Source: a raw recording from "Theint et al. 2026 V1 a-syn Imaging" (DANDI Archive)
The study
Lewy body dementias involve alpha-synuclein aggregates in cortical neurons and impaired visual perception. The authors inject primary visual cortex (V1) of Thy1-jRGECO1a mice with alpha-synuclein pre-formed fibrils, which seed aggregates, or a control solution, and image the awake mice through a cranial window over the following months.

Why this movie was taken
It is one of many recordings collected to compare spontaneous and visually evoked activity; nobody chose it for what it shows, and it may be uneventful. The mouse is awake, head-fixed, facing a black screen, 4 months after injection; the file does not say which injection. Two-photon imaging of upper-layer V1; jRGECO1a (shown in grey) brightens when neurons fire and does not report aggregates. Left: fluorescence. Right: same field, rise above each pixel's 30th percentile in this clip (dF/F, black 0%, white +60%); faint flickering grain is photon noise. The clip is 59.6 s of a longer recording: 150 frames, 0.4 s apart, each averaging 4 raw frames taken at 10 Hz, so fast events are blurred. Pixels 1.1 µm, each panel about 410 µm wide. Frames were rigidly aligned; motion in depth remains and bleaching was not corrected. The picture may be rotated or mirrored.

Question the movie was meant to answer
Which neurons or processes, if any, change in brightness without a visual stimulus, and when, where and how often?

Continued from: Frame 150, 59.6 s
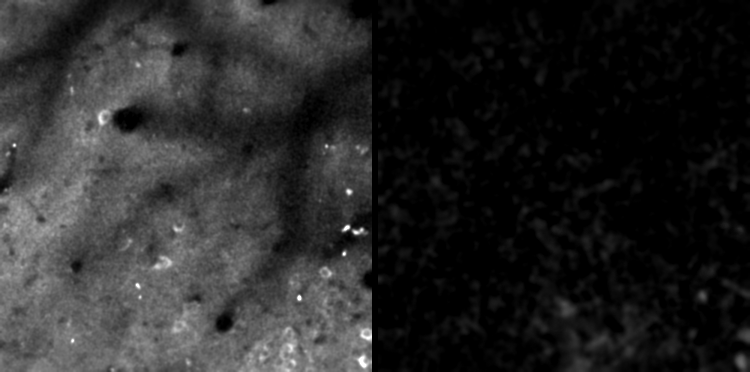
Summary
In upper-layer V1, spikes admit calcium, jRGECO1a brightens, and clearance dims it again. With a black screen, recurrent cortical input and arousal probably drive most firing. Over this minute activity was sparse and irregular, passing among single neurons in the cell-rich corner, beside the penetrating vessels and in mid-field.

The edge neuron was already raised at 0.0 s, then fired near 5.2, 11.2, 16.0, 24.4–26.8 and 53.6–55.2 s. The inner corner neuron was raised at 0.0 s and fired at 4.8, 11.2, 15.2 and 16.8–17.2 s, with little afterwards. The outer corner neuron fired at 37.2–38.8, 40.0, 42.0 and 42.8–43.6 s. The process-bearing neuron rose at 3.2–3.6 s, burst from 29.2 and again at 33.2 s, then fired at 36.4, 45.2 and weakly at 56.8 s. The cell-poor-region soma near the lower vessel peaked at 9.6, 16.8, 38.8, 43.6, 45.6, 47.6 and 51.6 s; the cell across that vessel at 8.4, 18.0 and 47.6 s. The soma beside the upper vessel flashed with its dendrites at 8.8 s.

The plane shifted in depth at 26.8–27.2 s and largely returned at 43.6 s. Other diffuse neuropil rises came without a clear change in the structures in view.

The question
Largely answered for cells in this plane. At least six neurons clearly and repeatedly brighten without a visual stimulus: three in the corner, the process-bearing cell and the two flanking the lower vessel. The edge neuron had five clear bouts after the start, with onsets roughly 5 to 29 s apart. Dendrites brighten with their soma at 8.8, 29.6–30.4 and 33.2 s. A compact source without a clear ring also recurs at 8.4, 44.8, 54.0 and 56.0 s.

The source of the diffuse rises, up to about a tenth above baseline, remains open: shared input or small movements. Which cells are seen before, during and after 27–43 s depends partly on depth. Calcium gives bouts, not spike counts, and cells out of plane are missed.

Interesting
1. A few neurons account for much of the firing, and the leading cells change: edge and inner neurons early, outer neuron from 37 to 44 s. Changing recurrent drive could do this, but the depth shift at 27 s confounds part of it. I am confident of the recurrence, less so of the handover. Rank event rates over the full recording, with volumetric imaging to control for depth.

2. The process-bearing neuron's dendrites fade faster than its soma after 30.4 s, then relight with it at 33.2 s. They therefore stayed in view, and either faster dendritic clearance or later low-rate spikes that invade dendrites weakly could explain the gap; in layer 5 cells of V1, low-frequency spikes do attenuate toward the distal dendrites (PMC6974354). Moderate confidence. Test with fast imaging of soma and dendrites plus electrical recording.

3. The two cells flanking the lower vessel peak in the same frame at 47.6 s but fire apart at 8.4–9.6 and 16.8–18.0 s, so shared input recruits them only sometimes. Low to moderate confidence. Longer recordings with running and pupil size would show whether joint bouts, and the diffuse rises, follow arousal.

